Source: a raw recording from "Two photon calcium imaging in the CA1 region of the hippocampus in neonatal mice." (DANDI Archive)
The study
The authors image CA1 in unanaesthetised, head-fixed mouse pups 5 to 12 days old, usually recording spontaneous movements at the same time, to relate the activity of pyramidal cells and inhibitory interneurons to movement and age.

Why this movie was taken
It is one recording of many in that collection, not chosen for what it shows, and may be uneventful. GAD-Cre pup 191205_191210_1, postnatal day 5, spontaneous activity, no stimulus. Field at the border of the pyramidal cell layer and stratum oriens. One grey panel: virally expressed GCaMP6s in pyramidal cells and interneurons, brighter when calcium rises. The tdTomato channel identifying interneurons is not shown, so cell types cannot be told apart by label. Excerpt of 59.36 s, 168 frames, about 0.36 s apart, each the average of 3 raw frames, so fast changes are blurred. Pixels 1 µm (nominal). Motion-corrected by the authors, edges trimmed, lightly smoothed, fixed contrast, gamma 0.8; bleaching not corrected. Body movements can shift the focal plane. The view may be rotated or mirrored. Logged movements: startles at 7.8 and 24.1 s; twitches at 12.6, 13.8, 16.5, 19.0, 19.5-20.7, 37.7, 42.1 and 57.3 s.

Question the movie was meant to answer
Which cells change in brightness during spontaneous activity, when, and is there any relation in time to the pup's logged movements?

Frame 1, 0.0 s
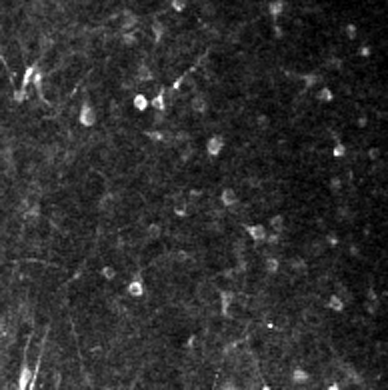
The pup's CA1 network is still being built: at postnatal day 5, pyramidal cells and GABAergic interneurons are wiring together and much of their activity is spontaneous. In newborn rodents, startles and twitches often coincide with hippocampal early sharp waves, and stimulating the body surface of P5-6 rats evokes the same waves and CA1 firing, which supports sensory feedback as the link (PMC10217913). When a neuron fires, calcium enters through voltage-gated channels and GCaMP6s brightens, decaying over a second or more, so each flash probably reports a burst rather than one spike. The experiment asks which cells flash, and whether they do so around the pup's movements.

Here scattered somata stand out at the border of stratum oriens, several as rings because GCaMP6s is largely kept out of the nucleus, and some with a process leaving the cell body. Fine neurites and a diffuse neuropil signal fill the space between them. Shape alone cannot separate pyramidal cells from interneurons. A few somata and thick processes are much brighter than their neighbours, but one frame cannot tell active calcium entry from heavy indicator expression or better focus. For the same reason it cannot show whether the network is at rest or already active, although the first logged startle is still 7.8 s away.

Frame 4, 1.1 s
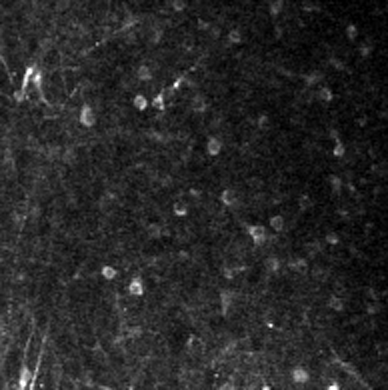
The network is coming down from activity that began before the excerpt. The diffuse signal from the neurites between the cells falls by about a sixth in 1.1 s across the whole field, and many somata fade with it. One soma whose brightness is nearly constant hardly changes, so loss of focus or bleaching explains little of this; calcium is probably being cleared by pumps and exchangers.

Cells differ in how far they fade. The brightest round soma loses about half its signal while keeping its ring-like outline, and its process-bearing neighbour dims much less. That cell-specific decline fits GCaMP6s decay after a burst and makes heavy expression alone a poor explanation for its initial brightness. One small soma, beside the bright ring-shaped cell in the lower part of the field, roughly doubles its signal instead, so at least one cell is still taking up calcium.

Some fine neurites disappear while other processes and a faint soma emerge, which may be changing activity or small shifts of tissue. No movement is logged in this interval, and anything before the excerpt is unseen, so the fading activity cannot be tied to a twitch or startle.

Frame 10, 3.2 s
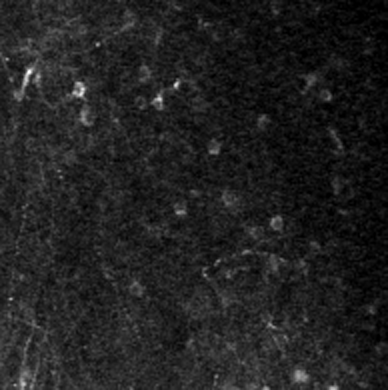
One neuron fires, probably a short burst, while the field around it continues to fall quiet. Beside the large oval soma in stratum oriens, a cell that was barely visible at 2.1 s lights up as a sharp ring by 2.5 s, with short processes at its edge, peaks at 2.8 s and has begun to dim by 3.2 s. The fast rise and slower fall fit GCaMP6s reporting calcium entry then clearance. Its oval neighbour shows no matching jump, which argues against a focal shift and for firing by a single cell. The diffuse neurite signal keeps decaying through this burst, so the cell does not draw its surroundings in.

The round soma sinks to a faint ring, and the lower pair also dims, including the small soma that was still rising a moment ago. This is probably the shared tail of the earlier activity, since a soma of nearly constant brightness does not dim with them. A curved, beaded neurite emerges by 3.2 s, either by calcium entry or by drifting into focus. No movement is logged here, so this firing has no recorded motor partner.

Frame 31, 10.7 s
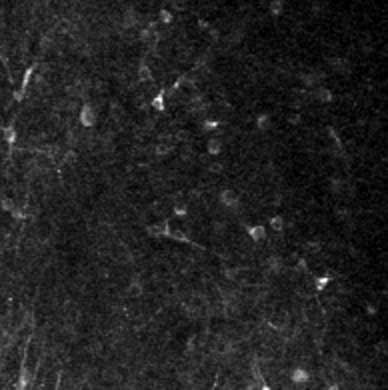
CA1 moves from one cell at a time to a weak but widespread response after the first startle. By 7.1 s, before the 7.8 s startle, a neuron beside a small ring-shaped soma has lit up along with its processes; it peaks at 7.5 s and then fades, so startle feedback cannot have started its firing. The diffuse neurite signal is still flat then.

At 8.2 s, within about 0.4 s of the startle, a soma at the stratum oriens edge and a small ring cell beside the triangular soma brighten together, and the oval soma climbs from 8.5 s onward. Over the same second the diffuse signal rises by about 13% in most of the field, peaking near 8.9 s, so many fine neurites probably take up calcium that no single soma reports. In other work, early sharp waves peak about 0.2 s after stimulation of the body surface (PMC10217913), so this timing suits movement feedback, although one startle cannot exclude coincidence.

At 10.3-10.7 s several compact somata and a branched process light up elsewhere, with only a small diffuse rise. At 2.5 to 3 s after the startle, local or spontaneous activity is the likelier source for these.

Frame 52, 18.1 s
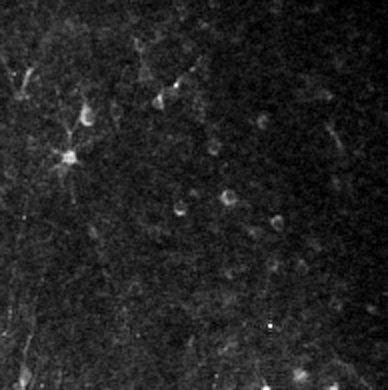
Each of three twitches is followed by a rise spread over much of the field, and the third is followed by the clearest single-cell burst so far. The diffuse neurite signal gains only a few percent after the 12.6 s twitch, and no cell flares. After the 13.8 s twitch it climbs to about 20% above its quiet level by 15.3 s. A process-bearing cell near the field's edge brightens from 14.6 s, at least one compact soma comes up with it, and a small branched cell follows by 15.6 s. Many cells blur at 14.2 s, probably from tissue motion, but outlines sharpen again while the rise continues, so it is not the blur.

At 16.3 s a multipolar neuron is dark; at 16.7 s, within about 0.4 s of the 16.5 s twitch, its soma is brilliant and its dendrites are lit tens of micrometres out. Calcium probably entered throughout the dendrites during a burst, with backpropagating spikes or synaptic input as candidate causes. Its radiating shape suggests an interneuron but does not prove it. Its soma stays very bright to 17.8 s, and by 18.1 s soma and dendrites are fading while the oval soma and a ring cell brighten. The short lag suits sensory feedback, though a shared central drive is also possible.

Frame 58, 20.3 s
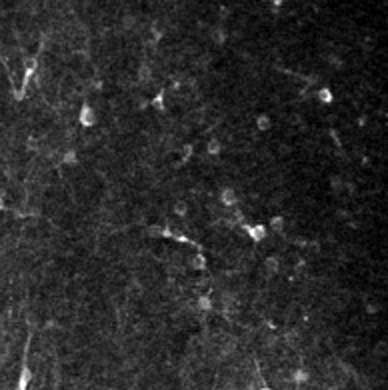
The whole field becomes active as the pup begins a run of twitches. At 19.2 s the diffuse neurite signal is at its quiet level; by 20.3 s it is 38% higher, and every part of the field takes part. A soma of nearly constant brightness stays sharp and changes little, so this is calcium entering many fine neurites rather than a change of focus.

Single cells stand out within it. At 19.5 s three rise in the same frame: the neuron beside the steady ring-shaped soma, barely detectable before and now bright with short processes; the oval soma; and the multipolar neuron, whose decay is interrupted by a second, smaller rise. They follow the 19.0 s twitch by about half a second and coincide with the start of the 19.5-20.7 s bout. By 20.3 s a compact soma near the field's edge, a bright varicose process with two nearby somata and a V-shaped neurite pair have joined.

Several ring cells hardly change, so the strong firing is carried by a minority of somata while weaker activity fills the neuropil. Sensory feedback suits the timing, and a central command driving both twitches and CA1 would look the same.

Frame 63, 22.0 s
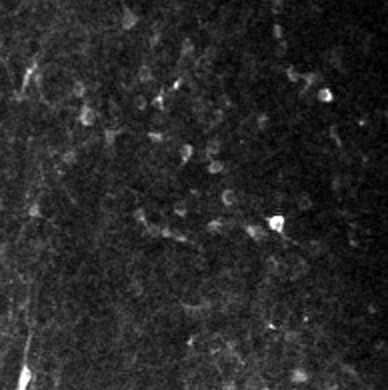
The field-wide activity peaks as the twitch bout ends and then decays, and one neuron fires abruptly on its falling side. The diffuse neurite signal reaches nearly 50% above its quiet level at 20.6 s and is still about 30% above it at 22.0 s. Near the peak a small process-bearing soma and the compact soma near the edge are bright, and a multipolar cell lights its dendrites at 20.6-21.0 s before dimming, all compatible with sensory feedback.

The soma that stayed a steady ring beside the 19.5 s responder is still a modest ring at 21.7 s; by 22.0 s its signal has risen about fourfold and a process is lit. A jump this large within one frame interval fits calcium entry during a burst. The adjacent responder keeps fading, so these neighbours do not fire as a unit. With no movement logged since 20.7 s, this burst is either late activity in a network that is still raised or spontaneous.

Several faint somata emerge from 21.0 s as others vanish, and some rings become crescents. Individual newcomers may owe something to local tissue shifts, but a soma of nearly constant brightness keeps its size, so a general change of depth is unlikely.

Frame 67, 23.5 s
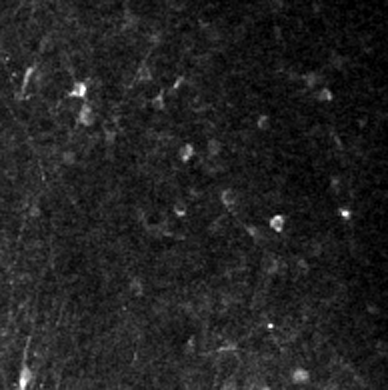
Single neurons keep firing in turn after the twitches, each probably in a short burst, while the field-wide activity drains away. The diffuse neurite signal falls from about 30% to 8% above its quiet level between 22.0 and 23.5 s. Against that decline, the small process-bearing soma in mid-field that had brightened at 20.6 s rises again at 22.4 s, peaks at 22.7 s and has clearly dimmed by 23.5 s: probably a second burst. As it fades, the cell above the oval soma, which fired alone near 2.5 s, starts to rise at 23.1 s and is brilliant by 23.5 s with short processes lit. A compact body near the field's edge, perhaps a small soma or a cut process, brightens in the same two frames.

The cell that fired at 22.0 s holds its brightness for about a second, then dims to a ring by 23.5 s, compatible with a longer burst or saturated indicator before calcium clears. Several fainter somata and branches also fade.

All three rises come more than 1.5 s after the twitch bout and precede the 24.1 s startle, so the startle's sensory feedback cannot have caused them. Spontaneous or lingering network activity fits better.

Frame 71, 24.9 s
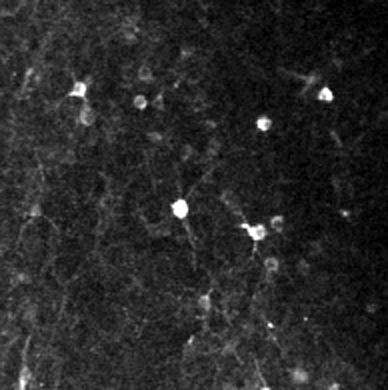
CA1 neurons fire in quick succession around the 24.1 s startle, and a field-wide rise grows with them. The ring soma with a bright lower rim, quiet at 23.8 s, is brilliant by 24.2 s with dendrites lit in several directions, so calcium probably entered soma and dendrites together during a strong burst. Its rise and the startle fall within about one frame interval, so which came first is unresolved. A round soma follows at 24.5 s. By 24.9 s a compact soma near it and a process-bearing cell are bright too; the latter is the 19.5 s responder firing again, while its ring-shaped neighbour dims.

Meanwhile the diffuse neurite signal climbs from 7% to 30% above its quiet level in nearly every part of the field, so the bright somata are the visible tip of a broader recruitment. This stagger over 0.7 s suits sensory feedback reaching immature circuits, where GABA may still depolarise some cells, but a shared central drive could produce both startle and firing.

A brief displacement and jagged dendrite edges at 24.2-24.5 s betray tissue motion. It is over within a frame or two while the signal goes on rising, so motion does not explain the recruitment, although individual faint branches are less secure.

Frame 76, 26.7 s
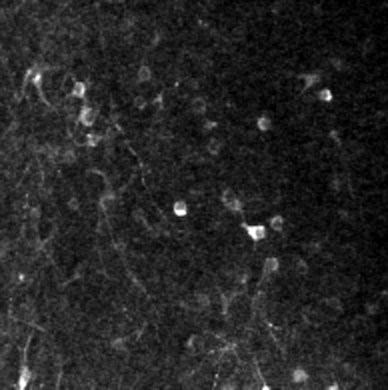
The activity around the startle reaches its peak about a second after the movement and then winds down. The diffuse neurite signal is highest at 25.2 s, 40% above its quiet level, and has halved by 26.7 s. The cell that led at 24.2 s loses its dendritic signal by 25.6 s, while its soma stays brilliant and then dims to a partial ring by 26.7 s. Thin dendrites, with more membrane per volume, probably clear calcium faster, though the soma is saturated until about 26 s, which exaggerates the difference.

The process-bearing 19.5 s responder brightens further until about 25.6 s before fading. A ring-shaped cell just beyond it jumps at 25.2 s and then declines, over a second after the startle with no new movement logged, so local network activity or delayed feedback could both explain it. Elsewhere, the 23.5 s responder fades as the oval soma beside it brightens by 25.6 s, and a neuron with a curved process near the field's edge rises gradually and stays bright.

A long beaded neurite, possibly an axon, emerges from 25.9 s, either by its own calcium rise or by a small local shift of tissue.

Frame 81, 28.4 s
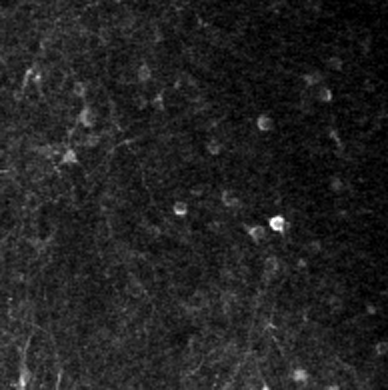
One neuron fires strongly as the field active after the 24.1 s startle returns toward baseline. The ring-shaped soma beside the process-bearing 19.5 s responder is modest at 27.4 s, clearly brighter at 27.7 s and brilliant by 28.1-28.4 s. Its neighbour fades steadily over the same frames, so a shared focal shift cannot explain both; one cell is probably taking in calcium during a burst while the other clears it. The opposite courses again show these neighbours need not fire together.

The multipolar neuron below the oval soma, which fired after the 16.5 s twitch, brightens again at 27.7 s, peaks at 28.1 s and shows a triangular soma with short processes. It sits in the same place with the same branches, and the oval soma changes little, so a weaker second burst is likelier than drift into focus.

Both rises begin about 3.5 s after the startle, with no newer movement logged, and the diffuse neurite signal keeps falling through them. They look more like spontaneous firing by single cells than direct sensory feedback. The beaded neurite largely fades by 28.4 s, probably through calcium clearance.

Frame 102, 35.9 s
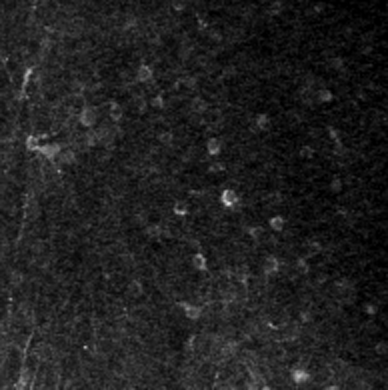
CA1 neurons keep firing one at a time through this stretch without logged movement, 4 to 12 s after the last startle, while the diffuse neurite signal stays near its quiet level, so these bursts are probably spontaneous rather than movement feedback. The soma that fired near 28 s has lost about a quarter of its signal by 29.5 s, then jumps back to full brightness at 29.9 s in a second burst before clearing calcium to an ordinary ring by 33.4 s. In the same frame a ring-shaped cell in mid-field rises modestly. It dims again by 32 s, then flares at 34.1 s with short dendrites lit and fades through 35.9 s, a second and larger burst while its neighbours hold steady.

A multipolar cell near the field's edge shows its dendrites at 29.1-29.9 s and then fades. The multipolar neuron below the oval soma clears its calcium as a broader, dimmer cell beside it emerges. A beaded process crosses the oval soma at 33.4-34.8 s.

A small diffuse rise, about 7%, accompanies the end of this sequence near 35 s without any logged movement. By 35.9 s a small ring soma and a cell at that process's end have appeared, before the 37.7 s twitch.

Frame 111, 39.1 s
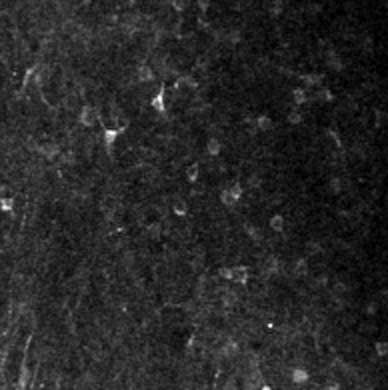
CA1 moves from isolated firing to a field-wide activation that starts with the 37.7 s twitch. Beforehand, the small ring soma on the margin of a broad, dim cell peaks at 36.3 s and clears calcium through the twitch, as does the 34.1 s mid-field responder, and a process-bearing soma at the field's edge peaks at 37.3 s, so those bursts cannot be feedback from it.

The diffuse neurite signal is flat until 37.3 s, begins to rise in the frame of the twitch and is 35% higher by 39.1 s, in every part of the field. The oval soma and a small round soma rise at 37.7 s and peak near 38.0 s, leaving their order relative to the twitch unresolved. Clearer followers come next: a triangular neuron and a soma at the field's edge are bright by 38.4 s, while a branched neuron emerges faintly then and is brilliant, dendrites lit, by 39.1 s. Lags of 0.7 to 1.4 s suit sensory feedback relayed and prolonged by immature local circuits, though one twitch cannot exclude coincidence.

Streaks at 38.4 s suggest brief tissue motion, so faint newcomers lower in the field are less certain. A soma of nearly constant brightness keeps its size and signal, which favours real activity elsewhere.

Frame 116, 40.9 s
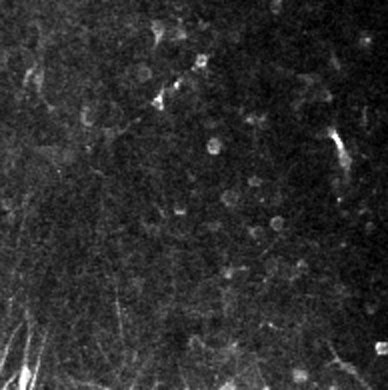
The network stays active long after the twitch and keeps recruiting. The diffuse neurite signal, already 35% above its quiet level at 39.1 s, rises slowly to about 50% above it by 40.5-40.9 s, with no further movement logged. A single twitch is therefore followed by more than 3 s of growing activity, which points to local circuits or continuing input, or to movement that was not logged, rather than one brief volley of feedback.

Individual cells take turns within it. The branched neuron that led at 39.1 s clears calcium to a trace by 40.9 s, and the edge soma that was bright with it also dims. A soma at the opposite edge brightens within one frame near 39.5 s, about 1.8 s after the twitch, and stays high. From 40.5 s a mid-field ring cell brightens in place, and by 40.9 s a thick dendrite-like process flares, its signal reaching a soma-like swelling. A process-bearing neuron at the lower edge rises more gradually.

A beaded neurite emerges beside the still-bright triangular neuron, then a small ring soma near its far end; a connection between the two cells is unproven. Some rings change shape, so small local shifts may add to the faintest changes.

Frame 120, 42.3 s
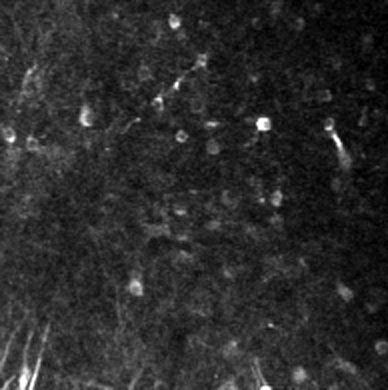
The field-wide activation holds, and CA1 neurons fire in two groups, one before the 42.1 s twitch and another around it. The diffuse neurite signal stays about 50% above its quiet level from 41.2 to 42.3 s, with only a slight dip at 41.9 s. A soma just above a steady ring cell lights up at 41.2 s with a short process, peaks near 41.6 s, then dims, a brief calcium transient. A cell at the field's edge rises in the same frame, and the oval soma, its signal now crescent-shaped, follows from 41.6 s and stays bright. All three precede the twitch, so they cannot be feedback from it.

A lower soma is already rising at 41.9 s and is bright by 42.3 s, so its order relative to the twitch is unresolved. At 42.3 s the round soma that fired after the 24.1 s startle becomes brilliant again and two smaller somata appear, quickly enough for early feedback or a shared central drive. Sideways streaks and blurred neighbours show tissue motion in this frame, so the smaller newcomers are less secure. The still-visible beaded neurite argues against a large shift.

Meanwhile, the 40.5 s mid-field responder and the edge soma that fired at 39.5 s fade, probably clearing calcium.

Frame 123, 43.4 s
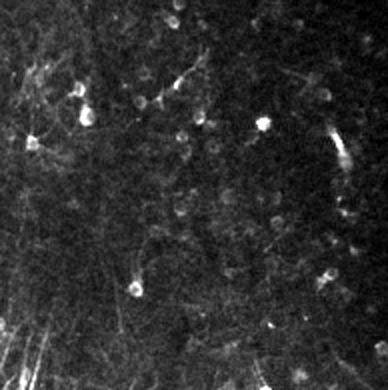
The 42.1 s twitch adds a second rise to a network that is still active, carrying the field-wide signal to its highest level so far. The diffuse neurite signal goes from 47% above its quiet level at 42.3 s to 59% at 43.4 s, and further somata join in sequence. A small branched neuron, the ring soma that fired at 36.3 s, is dim at 42.3 s, brighter by 42.7 s and peaks near 43.0 s with thin dendrites radiating from it, so calcium probably entered soma and dendrites during a burst. The cell above the oval soma, which fired near 2.5 and 23.5 s, follows, faint at 43.0 s and bright by 43.4 s, as the oval soma itself brightens. A mid-field ring cell and a soma pair lower in the field also rise in the last two frames. These lags of about 0.6 to 1.3 s resemble those after the 37.7 s twitch, which modestly strengthens the case for sensory feedback relayed through local circuits.

The soma that became brilliant at 42.3 s remains so after the streaking clears, favouring real firing over passing motion. The thick process rekindles from 42.7 s. A round ring cell appears abruptly at 42.7 s and one faint soma vanishes, so small local shifts make single newcomers less secure.

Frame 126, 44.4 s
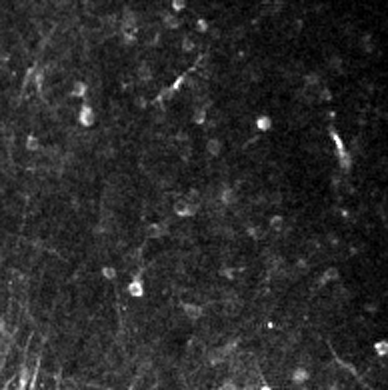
The field-wide activation begins to collapse, and only a few scattered neurons still join. The diffuse neurite signal turns down after 43.4 s and has lost over a third of its excess by 44.4 s, so neurites across the field are clearing calcium together. The small branched neuron clears fastest: its soma and thin dendrites fall side by side and both are nearly gone by 44.4 s, so its dendrites show no clear lead. The oval soma and its small partner dim more slowly, as does the soma that lit up at 42.3 s, and the lower soma pair also fades.

A small ring soma near the steady process-bearing ring cell emerges at 44.1 s and is clear by 44.4 s; both were bright together at the start of the excerpt. At the same time the edge soma that fired at 39.5 s brightens again. At about 2 s after the twitch, local network activity or spontaneous firing seems likelier than direct feedback. A triangular soma and several faint outlines appear as others vanish, which may be small local tissue shifts, though a soma of nearly constant brightness holds steady.

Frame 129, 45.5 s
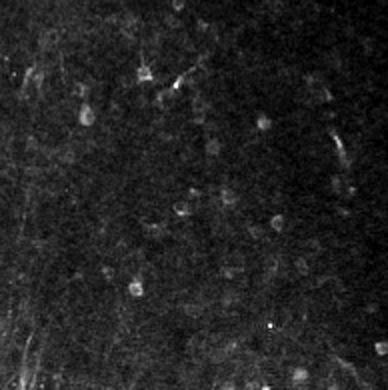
One neuron fires, probably in a short burst, while the network falls back toward rest. The diffuse neurite signal drops from 36% to 10% above its quiet level between 44.4 and 45.5 s, and most cells left bright by the earlier activity continue clearing calcium: the round soma that was brilliant at 44.4 s fades steadily, as do the oval soma and its smaller companion, and the thick process. A soma of nearly constant brightness does not dim with them, so this is a real decline rather than defocus.

Against it, next to the bright, slender neurite in stratum oriens, a triangular soma is only a dim outline at 44.8-45.1 s, then lights up by 45.5 s along with an upward process and a shorter branch. Because the soma already held that place and shape, calcium entry explains the jump better than drift into focus. Its shape suggests a pyramidal cell, but some interneurons look similar.

The new burst comes about 3.4 s after the 42.1 s twitch with no later movement logged, so spontaneous or lingering network activity is likelier than direct sensory feedback.

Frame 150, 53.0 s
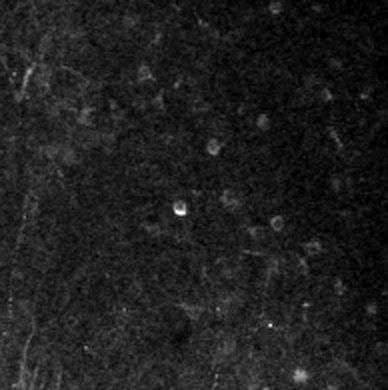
CA1 keeps producing small, single-cell bursts without any logged movement, now up to 11 s after the last twitch, while the diffuse neurite signal stays flat within a few percent of its quiet level. These bursts therefore do not spread through the field, which supports a spontaneous source within single cells or small local groups. The triangular neuron brightens in steps to a peak at 46.6 s, then clears calcium to a dim outline by 50.5 s. As it fades, three nearby somata are bright at 48.0 s: the oval cell's small companion and two beside the slender neurite. The oval cell and neurite are dimming meanwhile, so focus alone is a poor explanation. Shared input or local excitation could link these cells, but their sequence does not prove a connection.

A ring soma at the field's edge, bright at 45.5 s and nearly lost by 48.0 s, returns at 49.1 s, perhaps a further burst. At 50.8 s the mid-field cell with a bright lower rim, which led at the 24.1 s startle, flares within one frame with a dendrite lit. A ring cell above it brightens more modestly from 51.2 s, and both are declining by 53.0 s. Fine beaded processes low in the field appear from 50.5 s.

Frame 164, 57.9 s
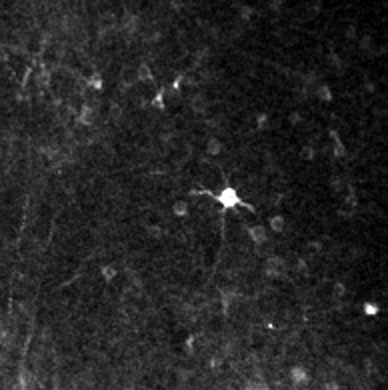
CA1 goes from one of its quietest stretches to a sharp, field-wide recruitment around the 57.3 s twitch. From 53.7 to 56.2 s the mid-field cell with the bright rim and the ring cell above it keep clearing calcium, and few other cells fire strongly. A small branched soma in stratum oriens lights up at 56.9 s, about 0.4 s before the twitch, so it cannot be feedback and may be spontaneous or part of a central drive. A ring-shaped neuron begins to brighten at 57.2 s; with frame averaging, its order relative to the twitch is unresolved. A cell at the field's edge flares by 57.6 s.

By 57.9 s the ring-shaped neuron is brilliant and several dendrites are lit, so calcium probably entered soma and dendrites during a strong burst. Its nucleus no longer looks dark, but the soma is saturated, so this says little about nuclear calcium. The soma held this place throughout, which rules out simple drift into focus. A triangular neuron joins, about 0.6 s after the twitch, a lag compatible with sensory feedback and similar to earlier twitches. The diffuse neurite signal, flat until 57.2 s, is already 21% higher, so activity is spreading well beyond these cells.

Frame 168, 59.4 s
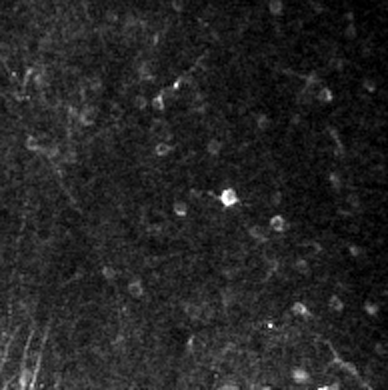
The field-wide response to the 57.3 s twitch peaks and winds down, with a few weaker followers. The diffuse neurite signal is highest at 58.3 s, 34% above its quiet level and about a second after the twitch, and has halved by 59.4 s. The multipolar neuron loses much of its dendritic signal by 58.6 s, while its soma, saturated at first, stays brilliant and begins to show a darker centre again only by 59.4 s. The faster dendritic decline resembles that after the 24.2 s burst. The small cell at the field's edge also steadily clears calcium.

A small ring cell peaks at 58.3 s and then fades. A soma with a short process follows from 58.3-58.6 s, about 1.3 s after the twitch. The ring cell nearest the multipolar neuron rises modestly only at 59.4 s. Late feedback or local network activity could drive them. Slender parallel processes and a branched one also emerge.

Over the minute, each logged twitch or bout and both startles are followed by a rise of the diffuse signal across much of the field, small after isolated early twitches and large after bouts and startles, while many single-cell bursts occur between them without one. CA1 activity here is thus closely tied to movement at the population level, and timing alone still cannot establish cause.

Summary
CA1 at postnatal day 5 works here on two levels. Across the field, the diffuse signal from fine neurites and unresolved cells rises and falls together: it is decaying at 0-3 s, then climbs after the movements, by about 13% after the 7.8 s startle, 9-21% after the 12.6, 13.8 and 16.5 s twitches, 48% with the 19.0-20.7 s twitches, 40% after the 24.1 s startle, 50% and then 59% after the 37.7 and 42.1 s twitches, and 34% after the 57.3 s twitch. These rises usually peak 1-2 s after the movement, except that the 37.7 s twitch opens about 8 s of sustained activity. A soma of nearly constant brightness keeps its size throughout, so focus and bleaching explain little of this. On the second level, single neurons fire probable bursts, some within the field-wide rises and others alone while the diffuse signal is flat or falling, as at 2.5, 7.1, 28.1, 29.9, 34.1, 45.5-48.0 and 50.8 s. Several cells fire repeatedly. From other work, stimulating the body surface evokes early sharp waves in newborn rats, and such waves also arise without movement (PMC10217913), so feedback plus local spontaneous activity is a plausible but untested explanation.

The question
The movie answers much of this. The diffuse signal rises by 19% of baseline on average in the second or so after a movement, against no net rise at randomly shifted times, and about two thirds of soma brightenings fall within about 2 s of a movement, in windows covering 37% of the movie. Clear examples that held their position are the multipolar neuron at 16.7 s, the process-bearing cell at 19.5 and 24.9 s, the bright-rimmed cell at 24.2 s, the round soma at 24.5 and 42.3 s and the multipolar neuron at 57.6-57.9 s. The relation is not exclusive: a small soma lights 0.4 s before the 57.3 s twitch, the 7.1 s burst precedes the startle, many bursts have no movement, and a small diffuse rise near 35 s has none. Frame averaging obscures order, a central drive could cause both movement and firing, and few movements were sampled. Cause and cell type remain unresolved.

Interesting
1. Adjacent neurons take turns. The process-bearing cell fires at 19.5 and 24.9 s, its ring-shaped neighbour at 22.0, 28.1 and 29.9 s. They may receive different inputs or be different cell types. I am confident in the opposite signals, not the cause. The tdTomato channel, longer recordings and paired patch recordings would test it.

2. Dendrites dim before somata after several bursts, including the 34.1 s burst, in which the soma was not saturated. Thin branches, with more membrane per volume, may clear calcium faster. It is not universal: soma and dendrites fall together in the branched neuron of 43.0 s. I am moderately sure of the pattern. Fast volumetric imaging with a static red reference would help.

3. The dark nucleus fills in during strong bursts, at 24.2, 50.8 and 57.9 s, but not during the weaker 34.1 s burst. Saturation can explain 24.2 and 57.9 s; at 50.8 s little of the soma is saturated. Calcium might reach the nucleus, where it could influence gene expression, but some indicator would have to be there, and light from out of focus could mimic it. I am unsure. Nucleus-targeted GCaMP imaged at higher resolution would decide.

